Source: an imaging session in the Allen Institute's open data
# Fast motion turns down nine in ten interneurons in a patch of mouse visual cortex

A strong visual stimulus is expected to recruit inhibition in the cortex. In this patch of primary visual cortex (V1), it did the reverse. The inhibitory neurons were busy while the mouse faced a blank grey screen, and a fast, high-contrast grating lowered the activity of 90% of them. Even most of the cells that a slow grating excited were suppressed once it sped up.

Two small groups went the other way. Eleven cells, all deep, were driven by fast gratings, nine of them at every speed. Another 28 answered fast motion strongly, but mainly while the mouse ran. Near the surface, a further group was most active when the animal had been still for half a minute or more.

## The circuit and the experiment

Cortical inhibition comes from several families of interneurons. Parvalbumin (PV) cells inhibit the cell bodies of excitatory neurons and tend to follow their average activity. Somatostatin (SST) cells inhibit dendrites and other interneurons, and favour large stimuli. VIP cells inhibit SST cells and are recruited by running. Lamp5 cells, which include the neurogliaform cells, dominate the outermost layer.

This mouse, a female aged four and a half months, made the calcium indicator jGCaMP8s in inhibitory neurons regardless of family. The recording, from the Allen Institute, followed 595 of them for an hour, about 9.5 times a second. They lay in a column 400 µm wide, at eight depths from 44 to 322 µm, roughly layer 1 to the bottom of layer 2/3. Their families are unknown, so every cell-type assignment below is a guess.

The mouse belonged to a learning study, but this session had no task or reward. She was free to run on a disc and did so for 20% of the time. She saw 1,092 drifting gratings in eight directions, each lasting two seconds and followed by one second of grey. Two blocks varied contrast from 5% to 80% at a drift rate of 1 Hz. Two others held contrast at 80% and varied the rate from 1 to 15 Hz, or 25 to 375 degrees per second. Bar width never changed, so speed and flicker rate rose together. There were also 28 gaps in the sequence, taken to be blank trials, and six minutes of unbroken grey.

The logged grating times ran 20 seconds ahead of the neural responses, and all timings here allow for that. Trials carried only a condition number, whose contrast, rate and direction were inferred from the orderly pattern of responses. A response is the change in a cell's fluorescence from just before the grating, as a percentage of its baseline (ΔF/F).

## Stronger and faster gratings suppress more cells

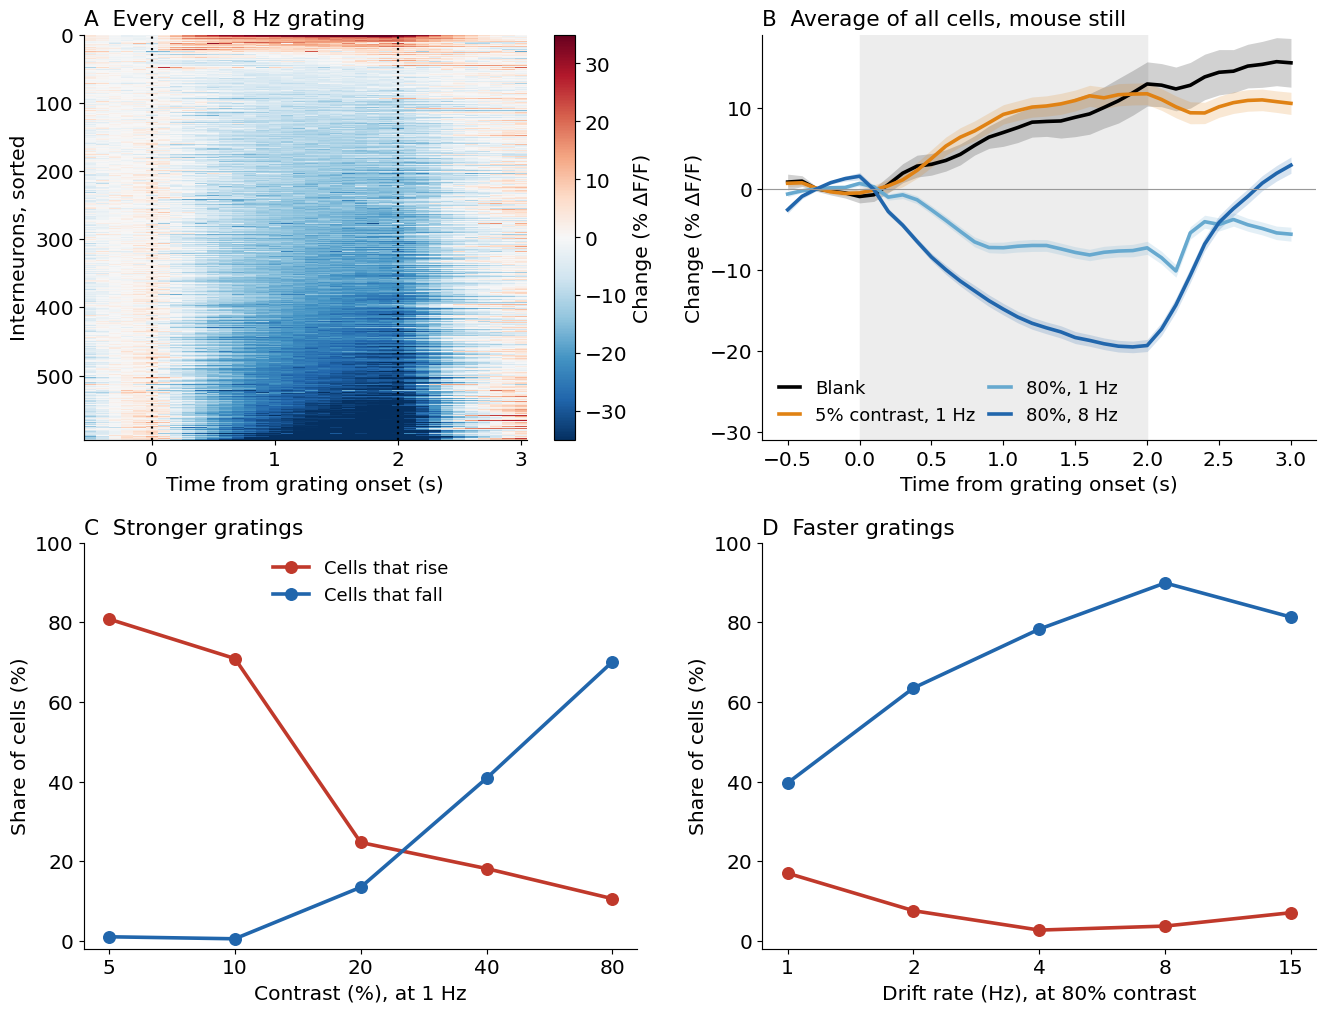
The share of suppressed interneurons grew with contrast, from 1% at the faintest level to 13% at 20% contrast and 70% at 80% contrast. It also grew with speed, from 40% at 1 Hz to 64% at 2 Hz, 78% at 4 Hz and 90% at 8 Hz, easing to 81% at 15 Hz. The two series disagree about the one grating they share largely because cells began each trial of the speed series more suppressed by the gratings before it. They fell to nearly the same level in both.

At 8 Hz, 535 cells fell and 22 rose, and the average response was −15%. The fall was under way by about 0.15 seconds and half complete by 0.6 seconds. The indicator's slow decay means that firing probably dropped sooner.

Movement did not cause this, since 91% of cells were suppressed with the mouse still. Nor did drift, since the early and late blocks gave 84% and 86% on their own. The surrounding mesh of inhibitory axons and dendrites also dimmed, by 10%, but 77% of cells still fell with all of that background light subtracted. Dilating blood vessels can darken such images (Yogesh et al., 2025) and may contribute. They are an unlikely main cause: the fall was fast, a few neighbours brightened at the same moment, and bright cells dimmed by their own repeatable amounts, from about 2% to 23% of their raw light.

This breadth is unexpected. High-contrast gratings are known to suppress VIP cells (Millman et al., 2020), but those are only about a fifth of the interneurons in layer 2/3 (Mesik et al., 2015). A survey of molecularly identified interneurons found most families predominantly excited by gratings, though these lasted only half a second (Bugeon et al., 2022). Suppression on this scale almost certainly crosses family lines.

The likeliest mechanism is a loss of excitation. In mouse cortex, strong recurrent excitation is held in check by inhibition, and excitatory and inhibitory firing can fall together (Sanzeni et al., 2020). If a fast, high-contrast grating quiets the local excitatory cells, the interneurons they feed would follow. Excitatory cells were invisible here, so this remains an inference.

## Faint gratings mostly let the circuit recover

At 5% contrast, 81% of cells rose, which looks like a strong preference for weak stimuli. But in the still mouse the cells rose almost as much on blank trials. The population reached 28% ΔF/F under the faintest grating and 26% on a blank, against 30% during the long grey period. Much of the rise was therefore recovery from earlier gratings. A modest true excitation remained. With running and starting level taken into account, the faintest grating added about four percentage points, and 131 cells exceeded their blank response while 34 fell short of it.

Superficial cells gave way to contrast first. At 20% contrast, 26% of the cells in the top three planes were suppressed, against 6% in the bottom three. At 40% contrast the shares were 54% and 27%, and at 80% both reached 70%. VIP cells, which prefer low contrast, could contribute, but the top planes lie in and just below layer 1, where Lamp5 cells should be common.

The deepest suppression was not the longest. In the speed series, the still mouse's population began each trial at about 15% ΔF/F. A 1 Hz grating lowered it by 6 points, and 4 were still missing nearly a second after it ended. An 8 Hz grating lowered it by 19 points, yet it regained its starting level in the same time. After 15 Hz it climbed 6 points above its start. Even that was well short of the 30% on the long grey screen, so one second was too brief for full recovery at any speed. One guess is that slow gratings drive the circuit and leave it adapted, whereas fast ones hold it down and tire it less.

## Slow-grating cells reverse sign, while a few deep cells stay driven

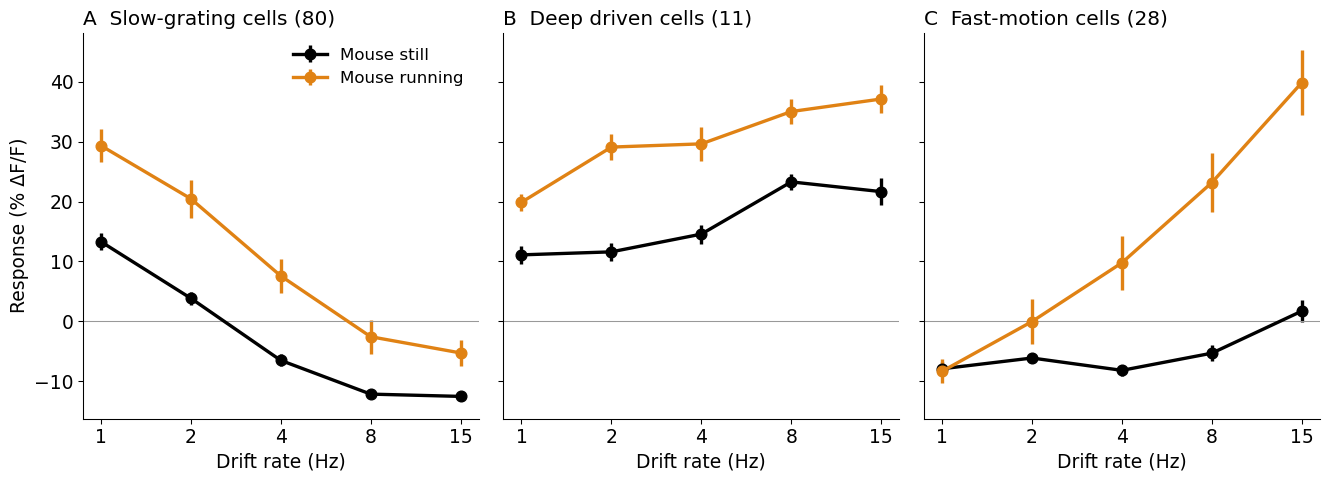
A slow, high-contrast grating excited 89 cells, or 15%. They made up 30% of the deepest plane and 13% of the planes above it. Nine belonged to the deep group described next. In the speed series, the other 80 rose by 18% at 1 Hz, crossed zero between 2 and 4 Hz, and fell by 10% at 8 Hz, where 69 of them were reliably suppressed. Running roughly doubled their response at 1 Hz, from 13% to 29%, and moved the reversal to between 4 and 8 Hz. They responded little to faint gratings and best at 40% contrast. A need for substantial contrast and a boost from running are both known traits of SST cells (Millman et al., 2020; Dipoppa et al., 2018).

Of the 22 cells that rose at 8 Hz, half may only have seemed to, because their surroundings dimmed. Eleven were convincing, and six of these brightened even in raw light. All eleven lay at 240 µm or deeper, where they made up 5% of the interneurons. Chance would place them all so deep about twice in 100,000 tries. Nearly all the cells that stood out in this way in one half of the session rose again in the other.

As a group, these cells were the mirror image of the majority. They were quiet on the grey screen, grew more active with contrast, and rose by 13% at 1 Hz and 25% at 8 Hz. Nine were driven at every speed. The other two needed faster gratings, and one of them was suppressed at 1 Hz. In the still mouse, the group's trial-to-trial fluctuations were shared with one another (correlation 0.52) far more than with other deep interneurons (0.12). They may be a distinct type near the top of layer 4, perhaps SST cells or cells with direct input from the thalamus.

It is tempting to make them the source of the suppression, but the evidence is weak. Across repeats of the same fast grating, a larger response in the eleven hardly predicted a deeper fall in the rest (correlation about −0.1, not significant). With slow gratings the two groups varied together (about +0.4). Shared swings in arousal could hide an inhibitory link, and more such cells may lie below the imaged depth.

## Running lets another group answer fast motion

Twenty-eight cells, scattered over all eight depths, gave little sign of being driven while the mouse sat still. Slow gratings suppressed them by 8%, and the 15 Hz grating, which lowered most cells by about 15%, barely moved them (+2%). When she ran, 15 Hz gratings raised them by 40% (panel C above). At 8 Hz, a rate that played no part in identifying them, running turned a 5% fall into a 23% rise. At 1 Hz it left their response unchanged.

These cells were not just reporting a burst of speed provoked by the grating. On trials when the mouse was already running and was slowing down, fast gratings still raised them by 22%, while slow ones lowered them by 9%. Their raw light rose by 13% at 15 Hz as their surroundings dimmed. The gate was not absolute, however. One oblique orientation at 15 Hz raised them by about 15% even in the still mouse, and it happened to fill about half the running trials. For the same mix of directions, the still response was about 10%, a quarter of the running one. The result rests on only 29 running trials at 15 Hz and 14 at 8 Hz.

The cause may lie upstream. Neurons of the visual thalamus respond more strongly, and to higher rates, when a mouse is alert (Reinhold et al., 2023). Running could therefore deliver a fast signal that is weak at rest. It could also make these particular cells easier to drive, since it lifted their activity between gratings from 18% to 61% ΔF/F. Whatever the route, state and speed together decided which interneurons were recruited. Outside the deep group, slow motion engaged one set in the running mouse and fast motion an almost separate one, with only three cells in common.

## Oblique gratings suppress more than horizontal or vertical ones

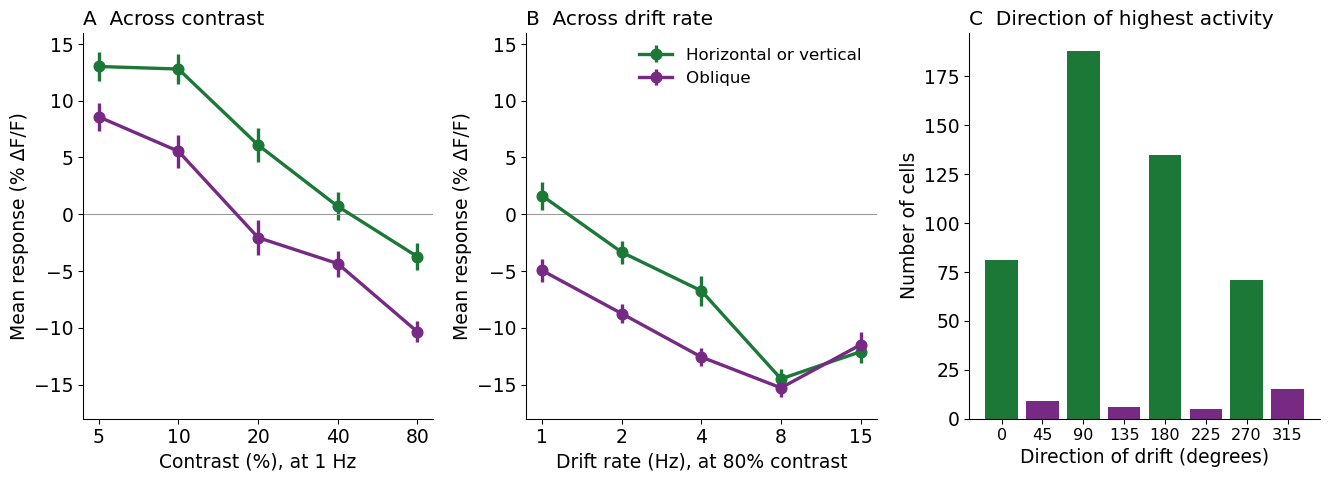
The interneurons shared an orientation bias to a striking degree. At drift rates up to 4 Hz, 437 cells were reliably more active with horizontal or vertical bars than with oblique ones, and only 11 showed the reverse. Of the 510 cells whose activity depended on direction, 93% peaked at one of the four cardinal directions, where an even spread would give half.

For most cells this meant weaker suppression. At 80% contrast and 1 Hz, oblique gratings suppressed 425 cells and cardinal gratings 243. The gap averaged six percentage points, so a cardinal grating needed about twice the contrast to push the population down as far. The gap appeared in all four blocks, in both stillness and running, and the mouse ran no faster for either kind of grating. With all background light removed, the count was still 336 cells to 24. At 8 and 15 Hz the gap vanished, perhaps because the cells had little activity left to lose.

Mouse V1 is known to over-represent cardinal orientations (summarised by Wiesbrock et al., 2022). An interneuron that pools many excitatory neighbours would average away their individual preferences and keep the bias they share. That would explain how a modest majority among excitatory cells could become near unanimity among inhibitory ones.

The bias also argues against the slow-grating cells as the cause of everyone else's suppression. Of those 80 cells, 73 leaned towards cardinal gratings, so they were most active when the others were least suppressed. The alternating pattern is firm, although the display itself could contribute to it. Calling its favoured half cardinal assumes that the directions were numbered from zero in the usual way.

## Superficial rest cells follow a slower clock

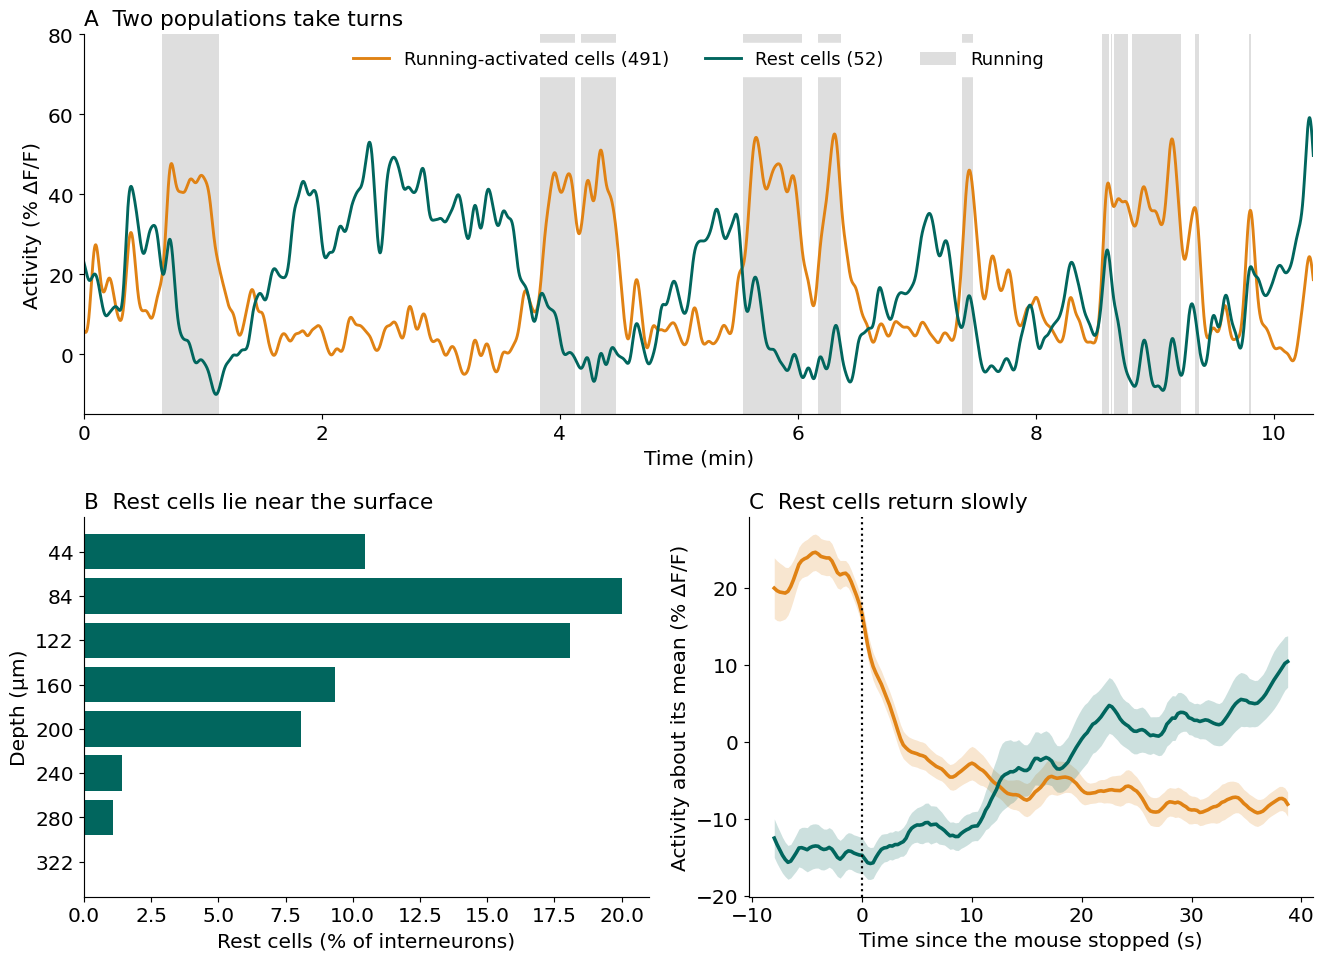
Running raised the activity of 491 cells, or 83%, as is usual for V1 interneurons. It offset the visual suppression without removing it. Under an 8 Hz grating the running mouse's population sat at 29% ΔF/F, about where the still mouse's sat on a grey screen, but far below the 49% reached when she ran on grey.

Fifty-two cells, or 9%, were instead more active at rest, and each kept that sign in both halves of the session. They made up 17% of the cells at 44 to 122 µm but only 1% of those at 240 µm or deeper. The count may be generous, because only 28 of them dimmed during running in raw light, about a dozen reliably. Like the majority, they fell under the 8 Hz grating, which suppressed 51 of the 52.

The two populations did not simply trade places. After 17 stops that were followed by a long rest, the running-activated cells lost half their extra activity in about 2 seconds. The rest cells were still climbing after half a minute, and took about 13 seconds to get halfway to that level, with a plausible range of 12 to 20.

Seven of the clearest examples, at 84 and 122 µm, behaved almost as one. Though up to 400 µm apart, they rose and fell together during stillness with a typical correlation of 0.77, against 0.29 among all rest cells and 0.16 among bright superficial cells in general. Stillness alone did not explain their activity. All seven were quieter during rests in the long grey period than during similar rests among the gratings, averaging 26% against 82% ΔF/F.

The rest cells' delay seems too long for simple release from inhibition by the running-activated cells. It suggests a neuromodulator that fades as arousal subsides. Interneuron subtypes that fire most at rest express more inhibitory receptors for acetylcholine (Bugeon et al., 2022). Their depth makes a neurogliaform subtype a reasonable guess for these cells. No pupil record was available to test the link to arousal.

## Little warning of movement, and almost no indifferent cells

The running-activated cells seemed to anticipate action. Across 136 movements that followed at least four seconds of rest, they rose by 4% in the half second before the disc clearly turned. But many of those movements were preceded by tiny shifts of the disc. For the 67 in which it had moved less than about a millimetre, the early rise was only 1% and not reliable. The rise also did not clearly distinguish a coming run from a brief twitch. These interneurons seem to accompany the first small movements more than they predict them.

Counting recovery as a change, fewer than 1% of the cells showed no reliable change with any grating, and those barely stood out from their background. That near-total involvement needs two qualifications. About 60 cells were so dim that their signals may partly belong to their surroundings, and a completely silent interneuron might never have been detected. Still, a search for excitation alone would have labelled most of this population unresponsive to strong gratings.

## What this session adds

In this one mouse, on one day, the upper layers of V1 kept most of their interneurons active in the absence of a pattern. High contrast, speed and oblique orientation each lowered that activity, and running raised it. Under fast motion, rising inhibitory activity was largely confined to a few deep cells and, mainly during running, a small additional group. Calcium signals do not measure the inhibition that excitatory cells actually receive, and a few strongly driven interneurons could supply a great deal of it. Whether the exceptional groups are separate molecular types, and whether the same balance holds in other animals, this session cannot say.

## Sources

Bugeon et al., 2022, Nature (PMC9279161). Dipoppa et al., 2018, Neuron (PMC5946730). Mesik et al., 2015, Frontiers in Neural Circuits (PMC4460767). Millman et al., 2020, eLife (PMC7591255). Reinhold et al., 2023, Journal of Neuroscience (PMC10008059). Sanzeni et al., 2020, eLife (PMC7324160). Wiesbrock et al., 2022, Frontiers in Cellular Neuroscience (PMC9588922). Yogesh et al., 2025, eLife (PMC12119086).

